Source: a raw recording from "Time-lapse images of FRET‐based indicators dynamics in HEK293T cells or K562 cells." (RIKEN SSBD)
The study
Clustered protocadherins are cell-surface adhesion proteins involved in neuronal self-recognition. Two separately transfected populations of live human HEK293T cells were mixed and imaged 24 h later. One expresses mouse protocadherin γB2 with the FRET donor mTurquoise2 in extracellular domain EC1, the other γB2 with the acceptor Venus in EC5. Both lack the intracellular domain.

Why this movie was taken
It is one of a set of one-minute close-ups of single donor-acceptor contacts, made to compare original with optimized linkers and matched with mismatched protocadherin pairs. This one is a matched pair with original (pre-optimization) linkers. Both panels show the same 27.6 x 7.2 µm field: top, cyan, donor (405 nm excitation); bottom, yellow, acceptor excited directly at 515 nm, not a FRET channel. One confocal plane, 60x, 60 frames about 1.05 s apart, 0 to 62.0 s. Between frames 10 (9.5 s) and 11 (10.6 s), a brief full-power 515 nm pulse was aimed at an undrawn 2.8 µm circle, about 80% from the left and 44% from the top of each panel, to bleach Venus. Donor brightening there would indicate FRET. Lightly smoothed, enlarged 3x, fixed contrast per channel, no drift or fading correction; temperature unknown.

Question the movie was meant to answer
Does donor or acceptor signal at the contact change after the pulse, and if so where and how over time?

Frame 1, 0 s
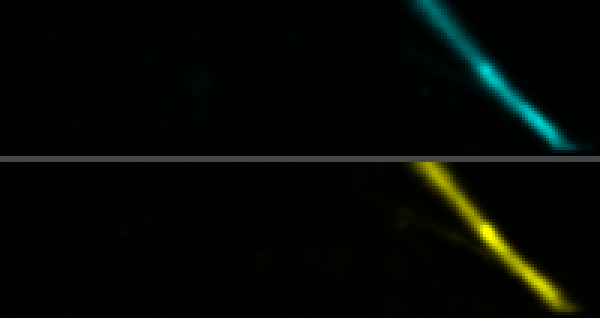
Two HEK293T cells are held together by γB2 protocadherin, seen edge-on as one thin contact across which donor and acceptor signals coincide. In other work, clustered protocadherins bind the same isoform on the facing cell through antiparallel EC1-EC4 domains, while membrane-proximal domains pair neighbours within one membrane, and the two kinds of bond together build zipper-like arrays. That geometry should bring mTurquoise2 in EC1 of one cell's γB2 near Venus in EC5 of the other's. Without the intracellular domain, adhesion here rests on the extracellular and membrane-spanning parts. That is no handicap to packing: in HEK293 cells the related γB4 forms ordered zigzag arrays only when that domain is removed or altered, while the full-length protein looks irregular (compared in PMC11830823).

Both proteins are strongly concentrated at the contact while the rest of the field is nearly dark, as expected if trans binding traps diffusing γB2 there. A faint strand leaving the contact carries Venus and also some mTurquoise2, so it may be a thin process or a sliver of overlap between the two cells rather than free membrane of one. The contact is not uniform: both markers peak at one spot, perhaps a denser patch of γB2 or a local membrane fold, and donor falls off more than acceptor toward one end, so their ratio varies.

Colocalization does not show FRET, because confocal resolution far exceeds its roughly 10 nm limit. The pulse, aimed around this bright spot, will destroy Venus; if Venus was quenching mTurquoise2, donor should brighten there. Any Venus recovery would report how freely γB2 exchanges within the contact.

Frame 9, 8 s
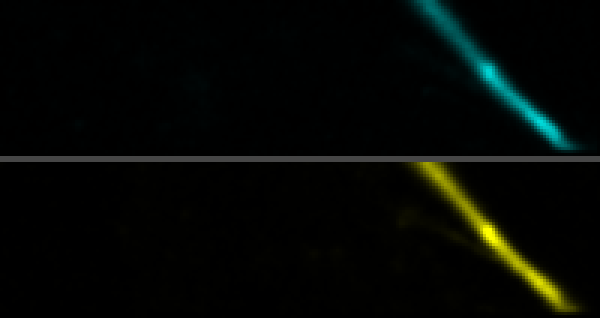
The γB2 contact holds steady in the seconds before the pulse. mTurquoise2 and Venus keep nearly the same distribution along it, and the shared bright patch stays in place, as does the faint Venus-labelled strand beside it. A patch this persistent is unlikely to be a passing vesicle, but it could still be either a dense γB2 cluster or a local membrane fold. The lower donor level toward one end also persists, so the two populations are not visibly evening out along the contact on this timescale.

A constant pattern does not mean the molecules are fixed. γB2 could be bound in a stable array, or could be exchanging with equal gain and loss at each point; only marking some of them, as the bleach will do, can separate these. Routine imaging causes at most slight acceptor fading here, so an abrupt local Venus loss or mTurquoise2 gain after the pulse would stand out against this baseline.

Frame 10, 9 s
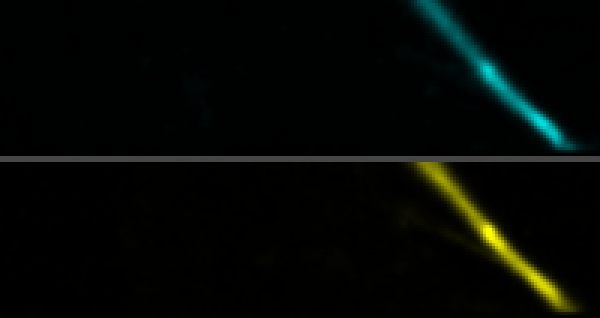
The γB2 contact did not visibly change in this last second before the pulse. mTurquoise2 and Venus keep the same distribution, the shared bright patch holds its place, and the small differences from the previous frame are no larger than frame-to-frame noise. The adhesion is therefore at steady state on this timescale, whether its γB2 is locked in an array or exchanging evenly.

This is effectively the pre-bleach reference. Venus is intact along the whole contact, so any quenching of mTurquoise2 by energy transfer is already included in the donor level seen now. The parts of the contact beyond the bleached circle can serve as an internal control: a donor rise confined to the pulsed segment would point to FRET, whereas a change along the whole contact would suggest focus drift or membrane movement.

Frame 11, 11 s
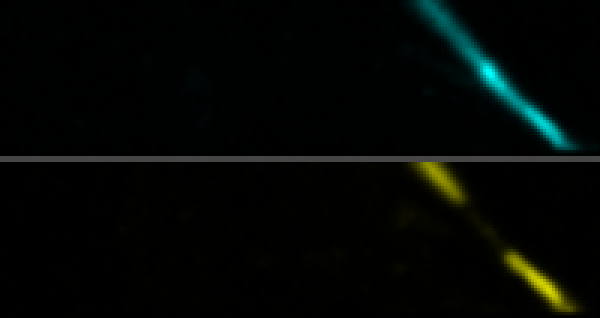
The pulse has destroyed most of the Venus in the aimed segment without disrupting the adhesion. Acceptor signal drops to about 7% of its earlier level there, over a gap about 3.5 µm long at half depth, a little longer than the aimed circle, while mTurquoise2 runs unbroken through it. The γB2 carrying Venus is therefore probably still in place but dark. The strand has also lost Venus where it meets the contact.

mTurquoise2 rises by about 20% in this one frame, and it does so along the whole bleached segment, not only at the bright patch. The rise ends where the Venus gap ends: the flank toward the brighter-donor end stays within about 1% of its earlier level and the other does not brighten overall. This is what release from energy transfer would produce, and it corresponds to an apparent transfer efficiency near 17%, averaged over paired and unpaired donors. Some trans-bound γB2 therefore probably holds EC1 and EC5 within FRET range.

Two artefacts could contribute. Bleached Venus may leave a donor-channel photoproduct, and in other work yellow-excitation light alone raised CFP and Cerulean by roughly 10-15% (PMC3072413). mTurquoise2 was not measured there.

The gap's edges are still sharp, so little intact γB2-Venus has moved in from the flanks yet. That fits slow exchange, but one frame is too early to call it immobile.

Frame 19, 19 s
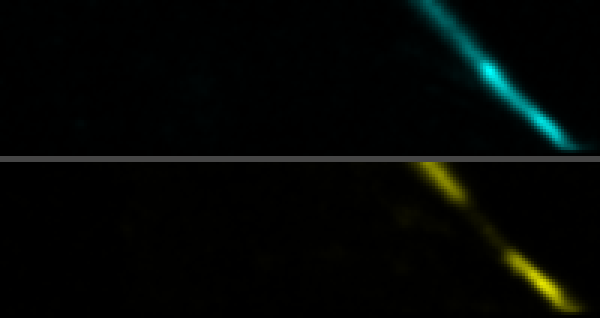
Most γB2-Venus stays locked in the contact over these eight seconds. The bleached segment remains dark between flanks whose edges are still nearly as sharp as just after the pulse. Freely diffusing membrane proteins typically cover one to a few micrometres in this time, enough to blur those edges and begin filling the gap, so trans binding, probably reinforced by cis bonds in an array, is likely holding γB2 in place.

The residual Venus trace in the gap may be very slightly stronger, without a front creeping in from either side. If real, it could be a small mobile pool arriving from membrane outside the contact, or some Venus returning from a reversible dark state.

mTurquoise2 remains bright at the patch, so its post-pulse level has not decayed while Venus stays missing. This is as expected if the donor was released from energy transfer and not re-quenched, though a stable photoproduct would persist too.

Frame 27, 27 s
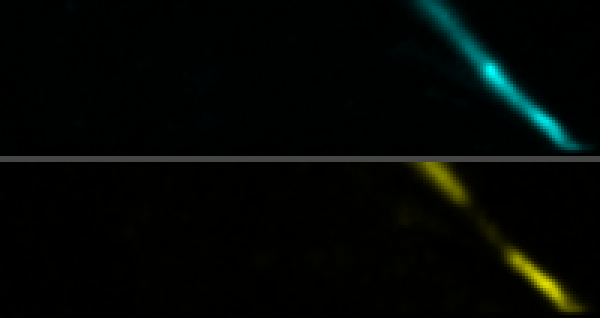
The γB2-Venus array is still holding most of its molecules in place about 17 s after the pulse. The bleached segment stays dark, and neither flank has visibly advanced into it or become clearly more blurred. The residual Venus in the middle of the gap has crept from about 6% of its pre-pulse level just after the pulse to about 9%, even though Venus in the flanks is fading. This supports a very small recovering pool, or a few percent of Venus returning from a dark state. It comes without a front moving in from either side, so it does not look like the flanks spreading inward.

Because these proteins lack the intracellular domain, cytoskeletal anchoring through that domain cannot explain the immobility. Extracellular trans binding, probably reinforced by cis bonds, is the likelier cause, although crowding in the narrow contact could contribute.

The contact itself is not still. It has slid sideways by about 0.2 µm since the start, carrying the patch and the bleach mark with it, so the array moves with the membranes.

mTurquoise2 stays about 20% above its pre-pulse level along the segment while Venus stays missing. That is consistent with lasting release from energy transfer, but this plateau adds no new evidence against a stable photoproduct.

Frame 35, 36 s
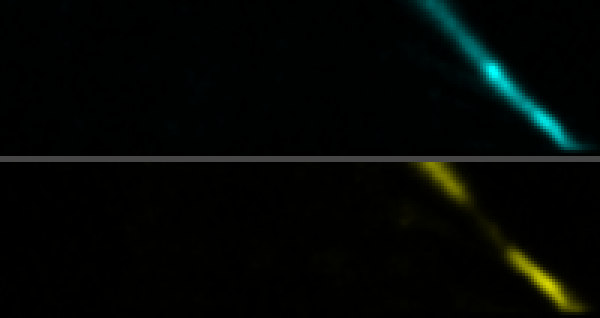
Most of the γB2 stays put along the contact about 26 s after the pulse. The bleached segment stays dark, and its edge toward the donor-poor end is as sharp as just after the pulse. The edge toward the donor-rich end has softened slightly. Even that softening corresponds to net spreading of only about 0.001-0.002 µm²/s. Free membrane proteins in other cells often move a hundred or more times faster, so this favours γB2 held in a bound array.

Venus has faded in both flanks without any matching gain in the gap, by about 10% in the donor-rich flank and over 20% in the donor-poor one. In the donor-rich flank mTurquoise2 is unchanged, so that loss is mild bleaching of Venus by repeated imaging. In the donor-poor flank mTurquoise2 has fallen by about 14% as well, so that end of the contact is probably also tilting or leaving the focal plane. Neither looks like γB2 leaving the flanks to fill the gap.

mTurquoise2 still peaks at the patch, and the whole segment stays about 20% above its pre-pulse level. With Venus still missing there, no re-quenching would be expected. The contact has now moved sideways by about 0.3 µm in all.

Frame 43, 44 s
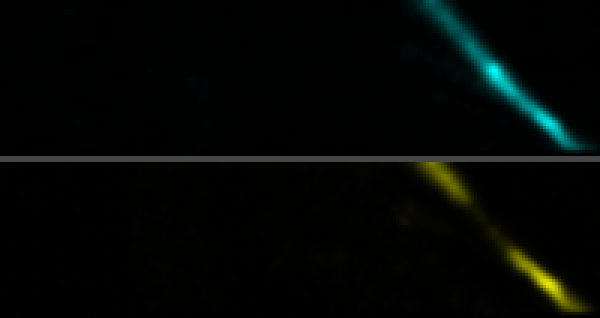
The γB2-Venus array remains largely locked about 34 s after the pulse. The bleached segment keeps only its faint residual trace. One edge is unchanged; the other, toward the donor-rich end, is a little softer than just after the pulse. Net movement along the contact is therefore at most about 0.002 µm²/s at the softer edge and slower at the other.

In other work, the trans bond of isolated γB2 domains has a dissociation constant near 22 µM (PMC5106212), so single bonds are weak and probably break and reform often. Such stability therefore suggests multivalency: a γB2 molecule that loses one bond is probably still held by its cis partner, and rebinds before it can diffuse away. In the same work the full γB2 ectodomain formed tetramers in solution, as expected if it makes both kinds of bond.

Venus in the flank toward the brighter end matches its level at 36 s, but it is about 10% below its pre-pulse level while donor there has changed by only a few percent. This is slow, progressive fading of Venus, with fluctuation on top.

mTurquoise2 still peaks at the patch and the segment remains about 20% above its pre-pulse level, so the donor gain is lasting but this interval does not further test FRET.

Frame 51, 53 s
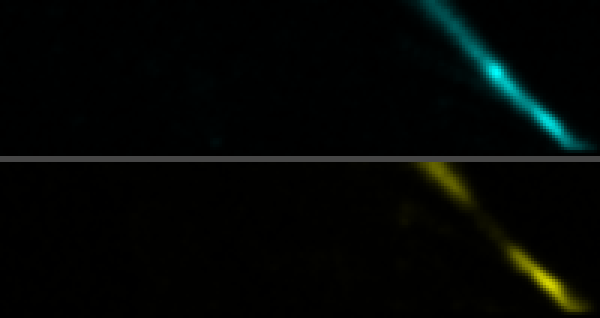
The γB2-Venus array changed little over these nine seconds and is still largely locked about 43 s after the pulse. The bleached segment keeps its faint trace. Its donor-poor edge is where it was and as sharp as before; its donor-rich edge is softer than just after the pulse and lies about 0.1 µm further into the gap, so slight spreading or local membrane rearrangement is possible there. Venus in the dimmer flank is weaker, about a third below its starting level, but mTurquoise2 has fallen there too and the gap gains nothing to match. Imaging fading plus loss of focus at that end is likelier than γB2 moving into the gap. The lack of filling also argues against much intact γB2-Venus arriving from free membrane or by vesicle delivery on this timescale.

The contact has now slid about 0.4 µm sideways since the start, while faint structures beside it, including the far end of the strand, have stayed put. The cells' own membranes are therefore moving, not the stage, and the bleach mark travels with them.

This immobility is measured only for the Venus-expressing cell's γB2. mTurquoise2-γB2 in the facing cell was not bleached, so its stable pattern, with the patch still brightest, could hide balanced exchange. Trans bonds to a locked partner would probably hold it too, and the lasting donor gain fits that, but it does not prove it.

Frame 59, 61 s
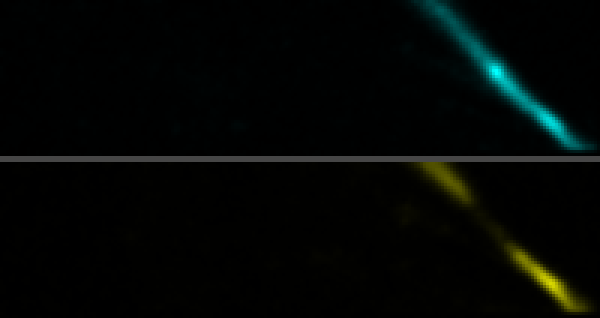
The γB2-Venus array is still largely locked about 51 s after the pulse. The bleached segment keeps only its faint trace, about 8% of the original Venus at its centre. One edge is as sharp as just after the pulse, and the other has softened by an amount equal to about 0.0015-0.002 µm²/s of spreading. γB2 bonds may still break and reform, but molecules probably rebind close to where they let go. Slower exchange over minutes remains possible.

mTurquoise2 still peaks at the patch inside the segment. Over the whole movie, then, Venus is lost locally with almost no recovery, while donor rises promptly by about 20% along the same segment and is still 17-20% up. Meanwhile donor in the flanks stayed level at one end and fell by about a fifth at the other. This is best explained by some trans-bound γB2 having held EC1 and EC5 within FRET range. A Venus photoproduct probably adds little: at the base of the strand, where Venus was also bleached, donor gained only about a third as much per unit of Venus lost, close to noise. Direct brightening of mTurquoise2 by the pulse is not excluded, and the mismatched pairs would test that along with dependence on trans binding.

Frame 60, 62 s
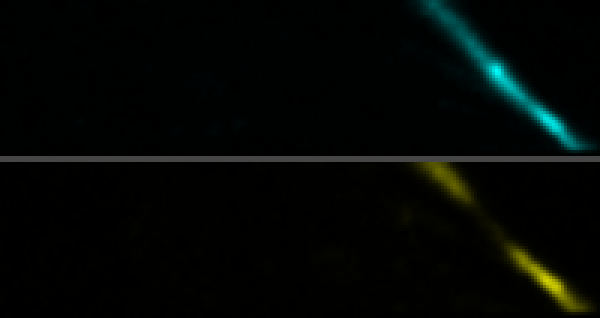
The γB2 contact did not change over this last second. The bleached segment still holds only its faint Venus trace, with flank edges where they were, and the small differences along the contact are within flicker. About 52 s after the pulse, the Venus-expressing cell's γB2 therefore still shows very little net exchange along the contact. The lack of return also suggests that most of the lost Venus was permanently destroyed rather than parked in a short-lived dark state.

mTurquoise2 keeps its peak at the patch, but that peak existed before the pulse, and donor is also bright in the flank where Venus is intact. Absolute donor brightness therefore reflects mainly how much γB2 is there. The FRET evidence is the change against each region's own starting level: the segment is still about 17% above it, while one flank is near it and the other about 20% below. Because donor fades or defocuses somewhat over the minute, the step at the pulse, about 20%, is the fairer figure for comparing linkers.

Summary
ΓB2 protocadherin on two HEK293T cells gathers where their membranes meet. In other work, antiparallel trans bonds, reinforced by cis bonds, build such arrays, and the related γB4 lacking its intracellular domain forms ordered zigzags between HEK293 cells (PMC11830823). From 0 to 9 s, mTurquoise2 and Venus shared a stable contact with one brighter patch. The pulse between 9.5 and 10.6 s removed about 93% of Venus from a segment about 3.5 µm long at half depth, while mTurquoise2 stayed continuous, so adhesion survived. Donor rose by about 20% along that whole segment in the first frame after the pulse and was still about 17% up at 62 s.

The segment remained largely dark for 52 s. Venus at its centre crept from 6% to about 9% in the first 15 s and then stopped gaining. One edge of the gap stayed as sharp as at first; the other, toward the donor-rich end, softened and moved in by about 0.1 µm. Net spreading along the contact is at most about 0.002 µm²/s, so most Venus-γB2 is effectively held in place. Throughout the movie the contact and its bleach mark slid sideways, by about 0.4 µm in all. Venus faded by about 15% in the donor-rich flank, from imaging. In the donor-poor flank Venus fell by over a third and donor by a fifth, so that end also tilted or lost focus.

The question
Yes, both signals change. Acceptor is lost locally within the aimed segment and shows almost no return to 62 s.

Donor rises where Venus was lost and not beyond: about 20% in the segment, unchanged in the donor-rich flank and slightly down in the other. It appears within one frame and lasts. This fits release from FRET, with an apparent efficiency near 17% averaged over paired and unpaired donors. Drift cannot explain a step confined to the bleached length. A Venus photoproduct is probably a minor part, because donor gained much less per unit of Venus lost on the bleached strand. Direct brightening of cyan proteins by yellow-excitation light, 10-15% for CFP in other work (PMC3072413), remains possible for mTurquoise2. Two sister contacts with original linkers gained about 14% each and two with optimized linkers about 30-36%, so a light effect alone is unlikely to explain the optimized gains; it could be a larger share here. Mismatched pairs are needed to show dependence on trans binding.

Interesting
1. The bleach mark travels with the contact and stays distinct, as if the γB2 array moves with the membranes as one unit. The movement belongs to the cells, not the stage: faint structures beside the contact, including the strand's far end, stay put. Several minutes of recovery, and γB2 mutants lacking cis or trans binding, would test what holds the array.

2. Donor falls more than Venus toward one end. The two cells may load γB2 unequally there, leaving unpaired Venus-γB2. Stronger quenching is less likely to be the whole cause, because the rise on bleaching was similar along the segment, but that end was not itself bleached. Bleaching Venus along the whole contact, or donor lifetime imaging, would separate these. Faster Venus recovery there would suggest unpaired molecules.

3. The faint strand beside the patch carries both markers. Its base loses about 80% of its Venus at the pulse and does not regain it in 52 s, so γB2-Venus exchanges slowly there too. Freely diffusing protein on open membrane should have refilled it, so the strand may be a thin zone where the two cells overlap. I am unsure, because it is near background. A membrane dye with a z-stack, and bleaching the strand alone, would help.

